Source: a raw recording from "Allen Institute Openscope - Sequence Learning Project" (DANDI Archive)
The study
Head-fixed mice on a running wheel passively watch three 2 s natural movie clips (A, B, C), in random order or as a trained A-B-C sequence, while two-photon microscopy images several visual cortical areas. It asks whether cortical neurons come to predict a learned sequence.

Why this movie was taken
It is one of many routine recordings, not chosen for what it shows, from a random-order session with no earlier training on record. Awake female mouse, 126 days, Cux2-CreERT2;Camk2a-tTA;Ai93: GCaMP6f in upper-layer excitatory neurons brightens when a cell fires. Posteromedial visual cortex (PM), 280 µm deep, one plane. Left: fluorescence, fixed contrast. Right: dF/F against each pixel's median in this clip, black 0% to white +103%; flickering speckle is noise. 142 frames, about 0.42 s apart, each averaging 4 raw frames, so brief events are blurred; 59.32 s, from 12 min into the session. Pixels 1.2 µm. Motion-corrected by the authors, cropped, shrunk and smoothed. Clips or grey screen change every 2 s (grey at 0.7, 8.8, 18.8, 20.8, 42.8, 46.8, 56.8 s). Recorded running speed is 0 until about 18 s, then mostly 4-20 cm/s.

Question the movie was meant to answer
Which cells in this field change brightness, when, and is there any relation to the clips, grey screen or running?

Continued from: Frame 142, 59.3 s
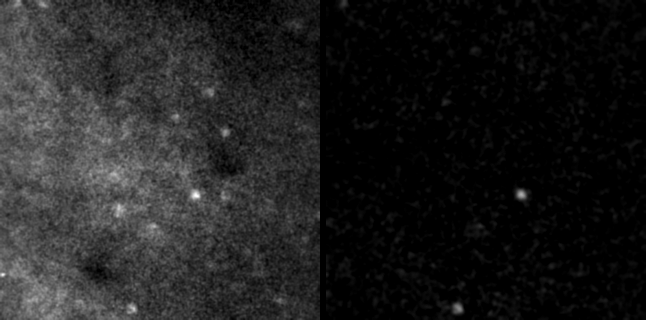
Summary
Upper-layer excitatory neurons in PM signal by spikes. Each spike admits calcium, which GCaMP6f reports as a rise in fluorescence that fades when firing stops. Over this minute, small and changing groups fired. The neuropil changed little except that it usually brightened when a clip replaced grey and dimmed when grey replaced a clip. At rest, one or a few cells were active in turn (0.0 to 17.7 s), and one corner neuron stayed elevated for seconds (about 5.9 to 18.5 s). A few seconds after running began, during long grey, roughly ten scattered cells were active (22.3 s), then most faded. A left-of-centre neuron burst at 23.1 s, just after clip A began, and again at 31.1 and 49.2 s. The neuron below the vessel-like patch burst at 27.3 s and was fading by 28.2 s. Another beside it lit its dendrites at 36.2 s, before a lull at 38.3 s. Several neurons fired repeatedly late in clip C (26.5, 30.7, 36.6, 46.7 s). Later grey periods ranged from near silence to strong activity in single cells (43.3, 47.1, 57.6 s). The movie ended with a central neuron dimming and a bottom-edge cell newly active (59.3 s).

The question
The movie answers this partly. Scattered somata brighten one or a few at a time, during clips, grey, rest and running, and activity in grey (10.1, 22.3, 57.6 s) shows that clips are not required. Set against the recorded clip order, some cells nevertheless look clip-timed. All four events of the left-of-centre neuron came 0.3-0.5 s after A began, in four of six A clips seen while running. A far-left neuron fired 1.7-2.1 s into C in five of the six complete C clips seen while running, and a right-edge neuron did so in four, though both also fired at other times. None of these cells fired to A or C in the first 17 s, at rest, so running, arousal or passing time may gate them. These cells were picked after looking and repeats are few, so tuning is suggested, not established. The neuropil followed the screen more plainly, rising at most grey-to-clip changes here and at all of them in two of the three other recordings compared. Running is less clear: active spots rose from about 2 at rest to about 11 at 21-27 s, but fell back to about 2-5 in the last 15 s at equal or higher speed. With random order, sequence prediction cannot be tested.

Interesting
1. At 36.2 s, a neuron's dendrites brightened with its soma, and had faded to a half or less by 36.6 s while the soma stayed bright. Back-propagating spikes followed by faster dendritic clearance could explain this. I am fairly confident of the dendritic signal, but less so of its cause, since a small focus shift may contribute and the soma saturates the display. Faster volumetric imaging, paired with somatic recording, could test it.

2. Clip C seems to evoke a short order of firing: the upper lobe of the left patch about 1.1-1.4 s in (26.1, 29.9, 34.1, 36.2 s), then the right-edge and far-left neurons at about 1.7-2.1 s (26.5/26.9, 30.7, 36.6, 46.7 s). This could be a feature-timed sequence. Confidence is moderate: the lobe failed in the C clips from 36.8 and 44.8 s, and the right-edge neuron also fired in clip B (17.7, 39.5 s). Aligning all repeats in the session by clip and running state, with shuffled controls, would test it.

3. Close neighbours often fired separately (13.9, 49.6, 57.2 s), suggesting different inputs or tuning. I am fairly confident of the separate timing, but not of its cause. Noise correlations against distance, measured over the whole session with neuropil correction, would test whether proximity matters.

